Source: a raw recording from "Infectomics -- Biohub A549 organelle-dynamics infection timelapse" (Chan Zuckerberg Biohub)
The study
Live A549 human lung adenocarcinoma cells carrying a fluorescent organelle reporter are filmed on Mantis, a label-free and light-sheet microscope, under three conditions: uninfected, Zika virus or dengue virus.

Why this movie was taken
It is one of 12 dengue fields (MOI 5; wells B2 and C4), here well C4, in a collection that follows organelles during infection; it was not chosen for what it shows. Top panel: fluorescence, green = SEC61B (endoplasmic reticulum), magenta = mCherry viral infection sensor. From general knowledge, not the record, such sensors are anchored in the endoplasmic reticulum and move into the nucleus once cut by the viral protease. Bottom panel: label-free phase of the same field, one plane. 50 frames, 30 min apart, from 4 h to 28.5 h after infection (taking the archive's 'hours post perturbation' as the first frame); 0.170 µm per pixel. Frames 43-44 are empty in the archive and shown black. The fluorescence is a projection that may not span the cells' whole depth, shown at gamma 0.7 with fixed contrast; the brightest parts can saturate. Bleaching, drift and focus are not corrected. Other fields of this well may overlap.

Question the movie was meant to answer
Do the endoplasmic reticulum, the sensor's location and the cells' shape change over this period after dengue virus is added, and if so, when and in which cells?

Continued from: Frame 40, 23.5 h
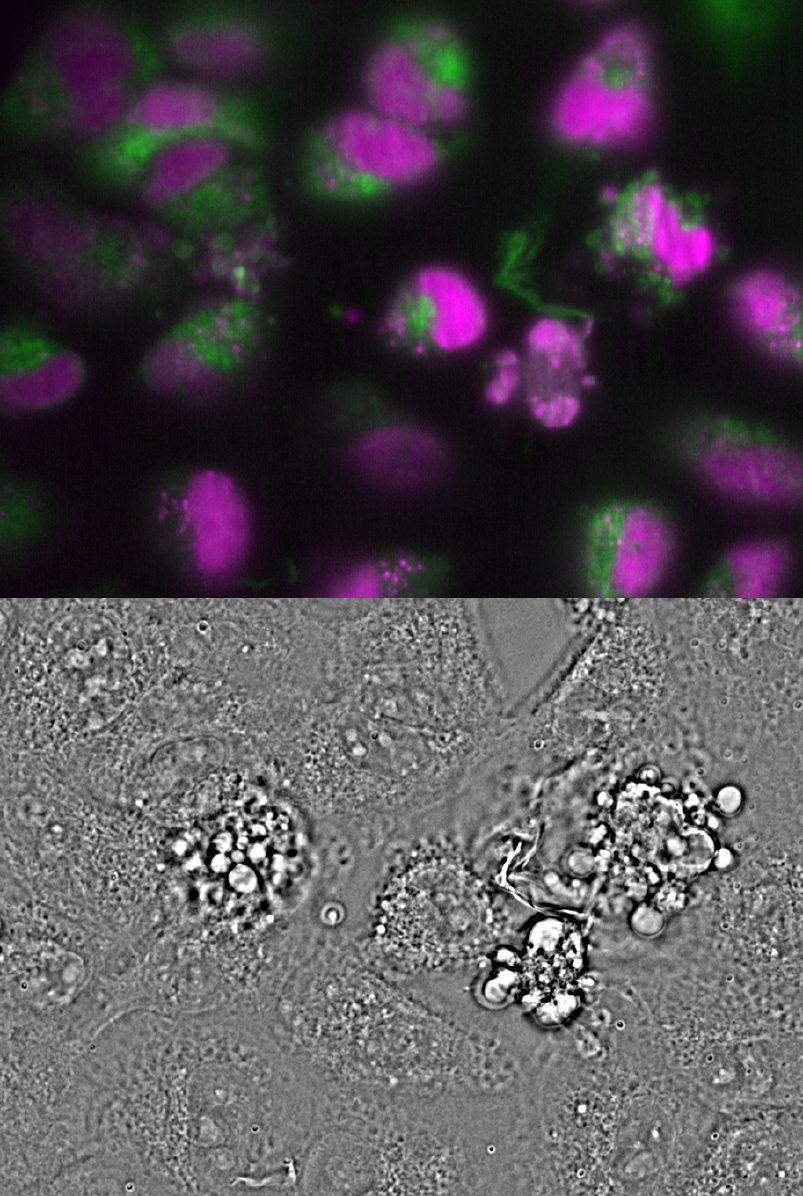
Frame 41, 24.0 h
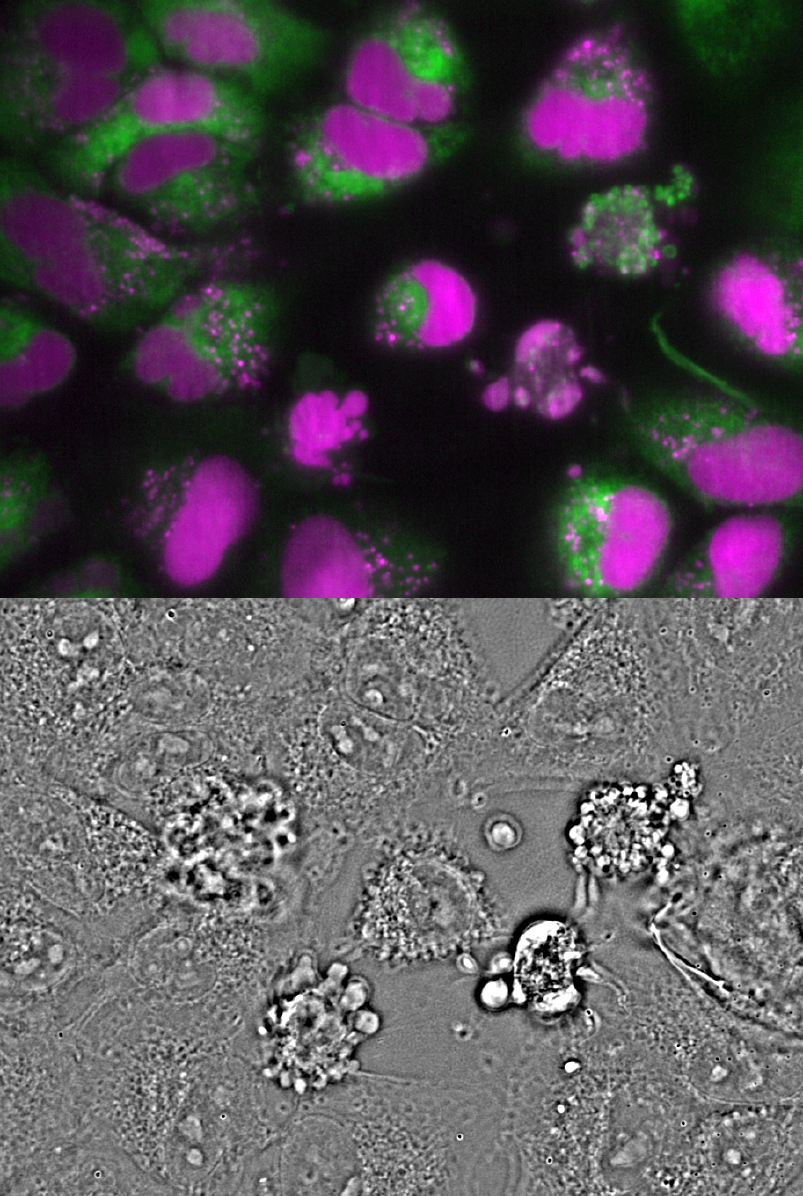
A fourth cell dies, the flat neighbour below the migrating cell's lower daughter. It is the sister of the second dead cell, both born in the 6.5 h division, so the two die 4 h apart. At 23.5 h it was spread around a smooth nucleus that looked dim only because the focal plane missed it; when last well resolved, at 19-20 h, that nucleus was strongly mCherry-positive. By 24.0 h it has pulled off the substrate into a ring of blebs. mCherry fills a bright lobed body with rounded buds, while almost no SEC61B is visible. Apoptotic contraction fits, with mCherry concentrated in a condensed nucleus or escaping into blebs. The brightening probably reflects compaction and focus rather than new cleavage.

The third cell moves quickly to a later stage. Its notched mCherry body is gone, whereas SEC61B persists in small rings and vesicles. Selective loss of a soluble protein while a membrane-anchored one remains suggests membrane rupture, probably secondary necrosis, although a shed nuclear fragment is possible. The second cell still retains mCherry, so dying cells do not leak on one timetable.

The lower daughter survives, its nucleus curved around a dense SEC61B patch. Surviving flat cells show continuous ER again, but sharper focus explains much of that. The bright right-edge cell has a steeper border, perhaps early retraction.

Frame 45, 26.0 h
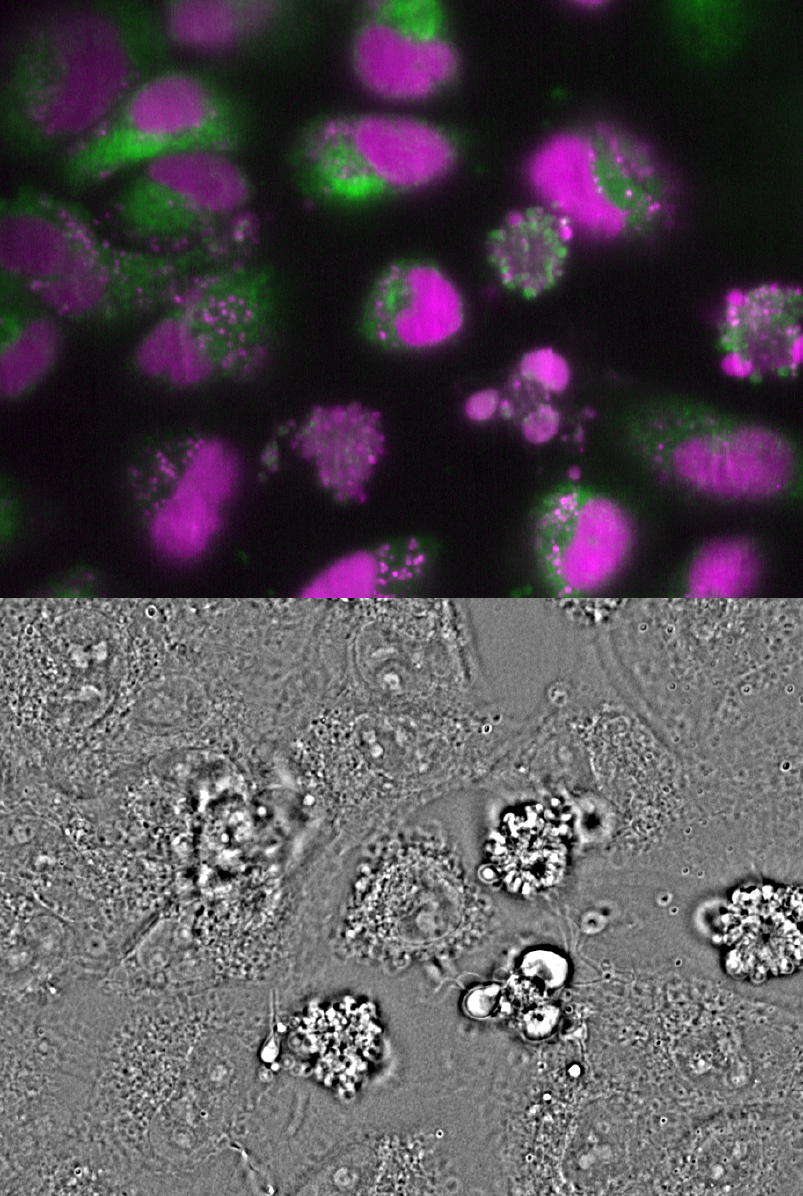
The bright right-edge cell becomes the fifth to die, so its steepened border at 24.0 h was probably early retraction. It still has an mCherry-filled nucleus at 24.5 h. By 26.0 h, after an unrecorded hour, it is a blebbing ball with no nucleus, SEC61B in marginal vesicles and mCherry regrouped into blebs. Four of the five dead cells had strongly mCherry-positive nuclei, and the binucleate cell a weak one that had been rising. This fits virus-induced apoptosis but does not prove it, since comparably bright neighbours survive.

The fourth cell's mCherry disperses by 24.5 h and is dimmer at 26.0 h, so the flare was brief, as compaction predicts. The third cell shows mCherry bodies again at 24.5 h and some at 26.0 h, so the rupture inferred at 24.0 h is doubtful. The second cell sorts mCherry into smooth, swollen blebs around a granular core, suggesting partly sealed membranes.

The lower daughter and the bright cell above the third cell survive, their nuclei curved around SEC61B-rich patches.

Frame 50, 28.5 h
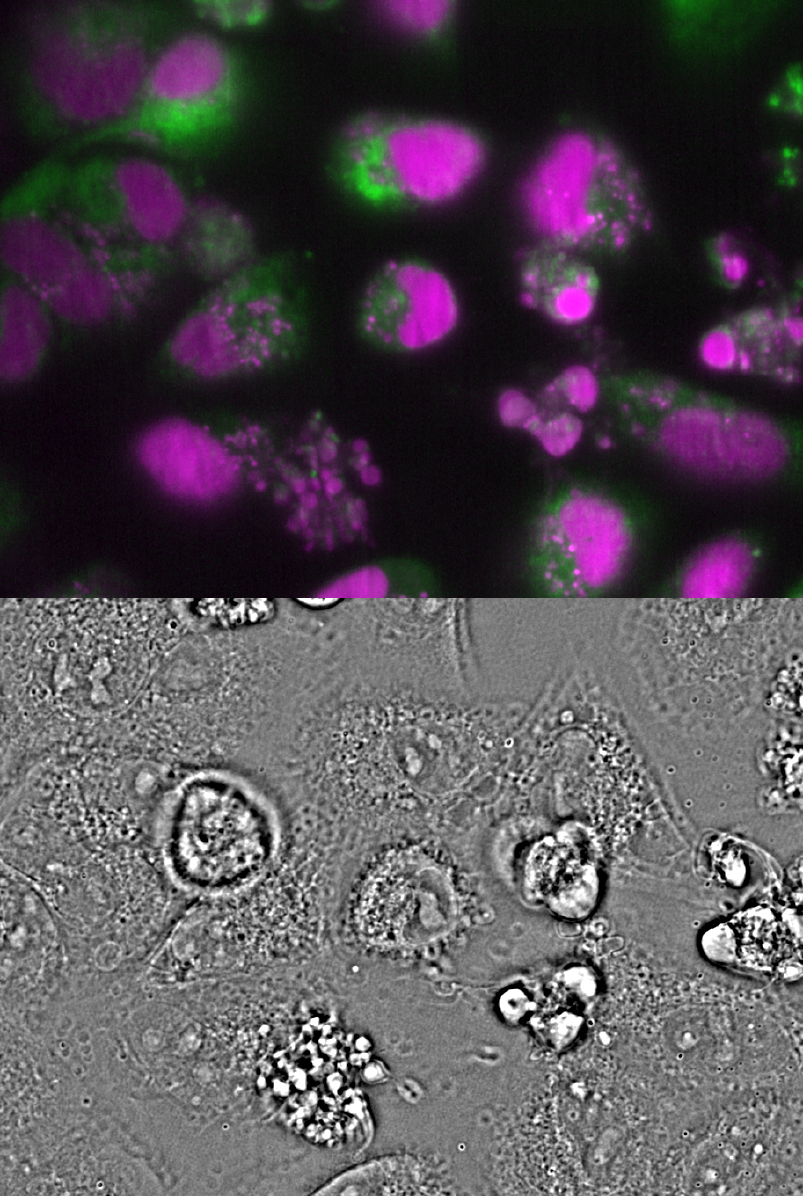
By the end, the dying cells sort their contents instead of simply leaking. The third cell turns from a ball of small blebs at 26.0 h into a few larger compartments, and by 27.0 h mCherry concentrates in one smooth sphere that stays bright while SEC61B remains beside it. The fifth cell forms a similar sphere and extends a beaded process by 27.5 h. Blebs have probably swollen with soluble mCherry behind sealed membranes, so the general rupture inferred for the third cell at 24.0 h can be dropped. The binucleate cell's remains instead round into one pale, smooth balloon, as in secondary necrosis.

A sixth death occurs at the top edge in one of the upper-left cell's daughters: a modestly mCherry-positive nucleus disappears by 26.5 h, leaving a blebbing, SEC61B-rich mass.

The lower daughter survives, its nucleus still curved around SEC61B, and another bright survivor's nucleus rotates. Most survivors keep nuclear mCherry without general ER collapse. In uninfected wells nuclei stay dark to the end, so the nuclear sensor here fits dengue protease activity. The cause of each death is less certain: bright cells survive, and one cell also collapses in the two uninfected fields compared.

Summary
A549 cells rely on ER for membrane and secretory protein production; dengue translates and copies itself there. SEC61B reports ER layout, and the sensor should release mCherry to the nucleus when viral protease cuts it. At 4 h nuclei were dark and mCherry sat in puncta. Diffuse nuclear mCherry appeared by 7.5-8.5 h and filled most nuclei by 13 h, at very different levels. Cells kept dividing: several completed mitoses before 18 h, and another was probable at 20.5-21 h. The migrating cell divided at 11 h; one nuclear-positive cell did so at 13.5-14 h, its daughters regaining nuclear mCherry. From 19.5 h death joined division. The binucleate cell, dim but slowly brightening, collapsed first, the brightest cell at 20 h, then others at 23.5, 24 and by 26 h, and a sixth by 26.5 h. Their ER fragmented into vesicles and blebs formed, as in apoptosis; some remains later swelled. Most surviving cells stayed spread with bounded, mCherry-positive nuclei and no general ER collapse.

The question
The movie answers partly. Sensor location clearly changes: nuclei are dark at 4 h, but most are mCherry-filled at 13 h, in divided and undivided cells; even the dim binucleate pair brightens five- to eightfold between 8.5 and 19 h. In two uninfected fields nuclei stay dark to 28.5 h, including after division, while a second dengue field of this well repeats the rise. The onset matches about 8 h reported for a similar sensor in dengue-infected cells (PMC9640912). Nuclear mCherry therefore very probably reports infection. Cell shape changes reversibly during mitosis, migration and partial retraction, and irreversibly in the deaths from 19.5 h (21.5 and 28.5 h). Six cells die here against one in the two uninfected fields, and four of the first five had strongly positive nuclei, so virus-linked death is likely; but bright cells survive, and no single death is shown to be viral. ER fragments clearly in dying cells; in survivors it often gathers beside curved nuclei, but focus and thickness prevent firm conclusions about remodelling.

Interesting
1. Cells with nuclear mCherry still divide, and daughters regain it. Infection, if the sensor reports it, does not block mitosis. Inherited mCherry can refill a daughter's nucleus, but uninfected daughters keep dark nuclei, so mixing alone does not mimic cleavage. The division is certain; infection of each cell is probable. Test: track lineages with an uncleavable sensor and NS3 or double-stranded RNA staining.

2. Nuclei curve around SEC61B-rich patches, including in the long-surviving lower daughter. Flaviviruses concentrate ER beside the nucleus (PMC10754076), but some uninfected nuclei curve too, a Golgi/centrosome region or crowding could do this, and at least one deformed nucleus recovered its oval shape. The shape is clear, viral origin low confidence. Test: three-dimensional imaging with NS4B, Golgi and centrosome markers, plus correlative electron microscopy.

3. Two sisters from the 6.5 h division both die, 4 h apart (20 and 24 h), each with a strongly positive nucleus. Dying cells also gather mCherry into smooth, bright spheres beside SEC61B vesicles (28.5 h), whereas the binucleate cell's remains become a pale balloon. A shared infection history might link the sisters, and sealed blebs may trap soluble mCherry; one pair may be chance, and condensed nuclei remain possible. Moderate confidence in the spheres, low in the link. Test: many tracked sister pairs, with a DNA dye, a membrane-impermeant dye, annexin V and a caspase inhibitor.

